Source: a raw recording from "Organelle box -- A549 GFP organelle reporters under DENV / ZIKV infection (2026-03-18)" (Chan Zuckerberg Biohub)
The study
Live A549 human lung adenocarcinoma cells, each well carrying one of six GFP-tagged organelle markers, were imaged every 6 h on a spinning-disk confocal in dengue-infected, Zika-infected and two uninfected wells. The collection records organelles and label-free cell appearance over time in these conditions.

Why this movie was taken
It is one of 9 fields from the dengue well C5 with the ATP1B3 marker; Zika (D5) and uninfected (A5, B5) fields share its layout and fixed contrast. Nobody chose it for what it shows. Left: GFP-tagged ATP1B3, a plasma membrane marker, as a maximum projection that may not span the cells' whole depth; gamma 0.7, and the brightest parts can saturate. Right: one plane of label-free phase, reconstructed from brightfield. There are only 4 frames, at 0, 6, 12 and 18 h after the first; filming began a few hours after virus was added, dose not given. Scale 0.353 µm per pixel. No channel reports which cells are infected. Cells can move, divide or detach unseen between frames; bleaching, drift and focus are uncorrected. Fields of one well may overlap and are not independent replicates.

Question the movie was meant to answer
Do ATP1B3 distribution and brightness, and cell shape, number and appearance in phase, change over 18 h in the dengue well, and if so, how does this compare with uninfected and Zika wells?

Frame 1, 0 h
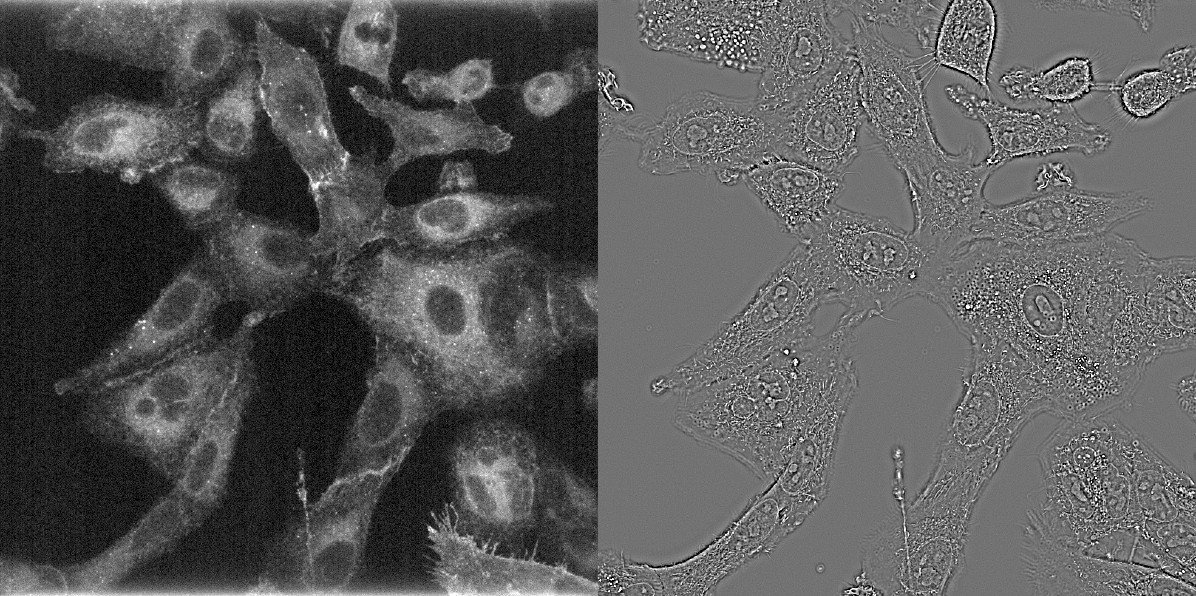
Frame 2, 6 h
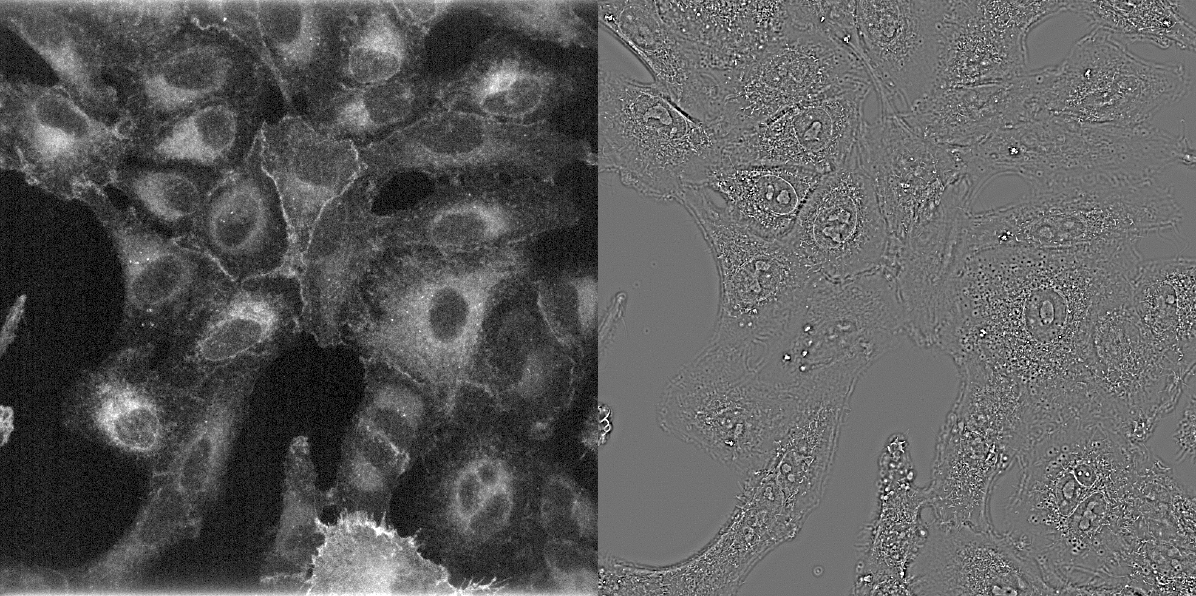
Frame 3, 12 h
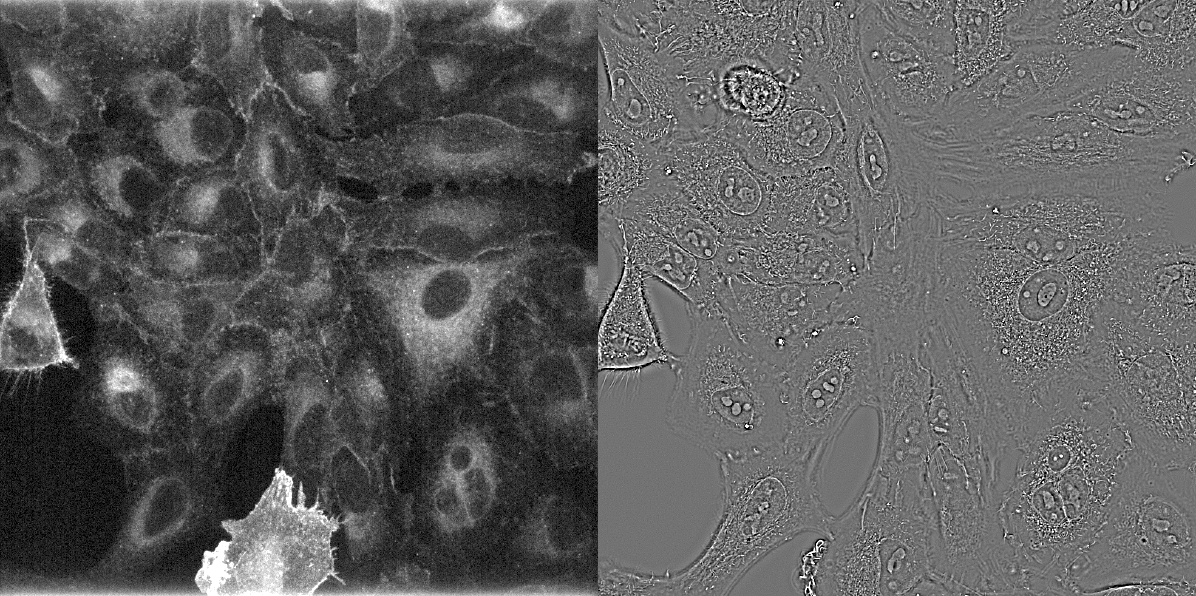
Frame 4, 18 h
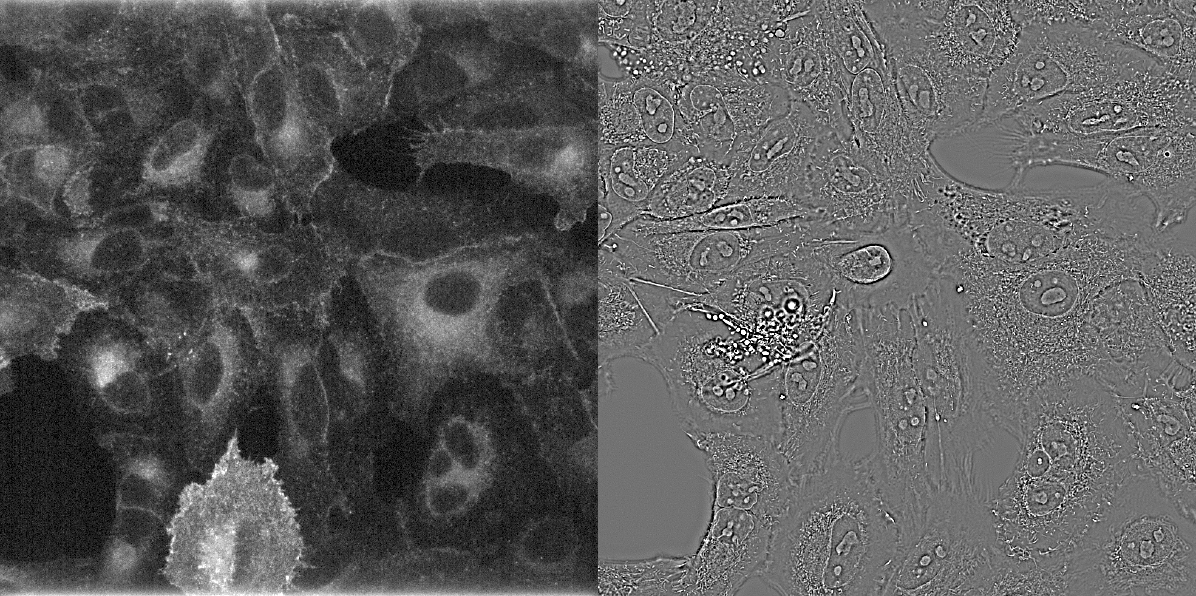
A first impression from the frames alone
ATP1B3 fades from the perinuclear pool while the sheet stays attached. Most cells keep their place in the sheet at 18 h but hold a dimmer ATP1B3 haze around the nucleus. Earlier measurements put the loss at about 20% of cell-covered signal here, 25% in a second dengue field and 23% in a Zika field, against under 5% in three uninfected fields. Flaviviruses repress host translation, so the ER pool, which needs constant synthesis, could drain before the surface pool. ER-associated degradation, faster export to the surface, or a focus or well difference could give the same loss. With one dengue well and one Zika well, this is an association only.

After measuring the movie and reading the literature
Dengue- and Zika-well cells dim in tagged ATP1B3
In 3 of 3 fields from one dengue well and one Zika well, a tagged sodium-pump subunit dimmed by roughly a quarter to a third over 18 hours while 3 of 3 uninfected fields kept their average brightness; the loss reached the cell edges as well as the region around the nucleus, and a published protein survey had already listed this protein as halved in dengue-infected cells of the same line.

What cannot be shown comes first: no cell's infection status is known, there is one well per virus, and axial focus, laser power and protein synthesis were not measured. The cause is untested.

ATP1B3 is the beta-3 subunit of the sodium pump, made in the ER and sent to the surface. The first reader saw it fade around the nucleus and proposed that the ER pool drains when the virus represses translation.

The fading is real. By 18 h, 61 of 66 perinuclear rings in three infected fields were below their field's starting median, against 42 of 70 in three uninfected fields. Whole-cell mean fell 23, 36 and 32% in DENV_1, DENV_7 and ZIKV_4, and changed by +1 to +5% in the uninfected fields. Mean ratios did not overlap at any of three thresholds. Uninfected fields argue against bleaching and, at equal cell cover, against crowding.

The location is only partly as described. Peripheral signal fell too, to 0.74-0.81. The perinuclear median fell somewhat further (ring/periphery 0.77-0.81), but uninfected fields also drifted that way (0.85-0.97). Contact-like ridges held up in two infected fields and not in DENV_7. So the loss reaches the whole cell, with a small perinuclear excess and no measured order between pools.

Several measures go against a clean story. The brightest perinuclear pixels fell as much in one uninfected field (0.76) as in infected ones (0.71-0.87). An interior median in another uninfected field reached the infected range. Area times mean rose until 12 h in DENV_1 and until 6 h in ZIKV_4 before falling. Compaction of the remaining label is visible in DENV_7 and ZIKV_4 but significant only in DENV_7.

Could processing produce it? The maximum projection may miss part of the cell, so flattening or a focus shift confined to the infected wells could mimic loss. Gamma and averaging are unlikely causes: the fall survives linearisation and several masks, saturation was at most 0.2%, and blurring cost 3-7%. Only six of 33 fields were examined.

Reduced synthesis fits dengue's repression of translation in A549 cells (PMC5225315); degradation would look the same. Compaction would fit ER gathering in replication compartments (PMC10754076).

The record has no paper. The nearest published result lists ATP1B3 at half the mock level in dengue-2-infected A549 cells (four peptides, nuclear fraction; PMC3966871). The direction was therefore known for dengue. Left as new are the live time course, the Zika well and the distribution. Next: all fields, replicate wells, antigen staining, and the archive's other GFP reporters.

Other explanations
1. ER drawn into a compact juxtanuclear replication compartment, leaving other cytoplasm dim (known for ZIKV and DENV, PMC10754076). For: compact masses in DENV_7 and ZIKV_4; ring contrast up in 51/66 v 28/70 rings. Against: significant in DENV_7 only; uninfected cells have caps too; does not explain the fall of total signal. Contributes about 0.4, as sole cause 0.1.
2. Enhanced degradation (ERAD, lysosome). Fits a whole-cell fall; nothing here separates it from reduced synthesis. About 0.2.
3. Faster export to the surface. Against: periphery falls to 0.74-0.81. Weakly for: ridges fall less than haze in DENV_1 and ZIKV_4. About 0.05.
4. Spreading, flattening or crowding, which also changes a maximum projection. Against: uninfected1_6 and uninfected1_2 reach covered area 0.92 with mean 181-186, while infected fields at 0.84-0.91 have 103-124. About 0.1.
5. Bleaching or general lamp drift. Against: uninfected fields on the same schedule are stable. Below 0.05.
6. Axial focus or z-range drift in these wells. Lateral sharpness gives no consistent loss, but DENV_7 dipped at 12 h (0.83>0.72>0.79). About 0.12.
7. Plate position or unequal medium handling. Not excludable with one well per virus. About 0.12.
(Rivals 1, 2 and 4 may act together; figures are not exclusive.)

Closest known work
PMC3966871 (opened at passages), nearest: SILAC proteomics of DENV-2-infected A549 cells; Table 2 lists ATP1B3 at 0.50 of mock (4 peptides, nuclear fraction; extracts used for the validation blots and MS were harvested at 24 h p.i.). Same: protein, dengue, cell line, direction. Differs: endogenous protein, bulk fraction, one time, not singled out or blotted in the passages read. Left as new: live time course, Zika well, distribution within cells.
PMC5225315 (opened at passages): DENV and ZIKV repress host translation at initiation; shown for DENV in A549. Same: proposed mechanism. Differs: no ATP1B3 in the passages read, no live reporter.
PMC10754076 (opened at passages): ZIKV concentrates ER in perinuclear compartments (50.9% of ER signal v 26.7% in controls); DENV also replicates in them. Same: compact juxtanuclear masses. Differs: ER marker, not a plasma-membrane protein.
PMC7363852 (opened at passages): Na+/K+-ATPase inhibitors block ZIKV; the passages found did not report pump abundance after infection.
PMC13705241 (opened at passages): broad loss of adhesion proteins in West Nile-infected Huh7 at 48 h; no ATP1B3 in the passages found.
PMC7708840 (not opened; abstract): ZIKV reorganises central ER.

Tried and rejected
Loss confined to the perinuclear pool: rejected, the periphery falls in 3 of 3 infected fields; only a small perinuclear excess remains (ring/periphery 0.77-0.81 v 0.85-0.97). Contacts preserved: not general, ridge ratio 0.67 in DENV_7. Lateral blur as cause: a deliberate blur lowered the mean by only 3-7%, but this does not test axial defocus. Bleaching: rejected by uninfected fields. Compaction as a general effect: fraction of pixels >2x local mean rose in infected (.013>.019, .005>.030, .022>.028) and fell in uninfected fields (.008>.003, .019>.011, .014>.004), but ring contrast is significant only in DENV_7. Per-nucleus totals not used: hand counts are incomplete.

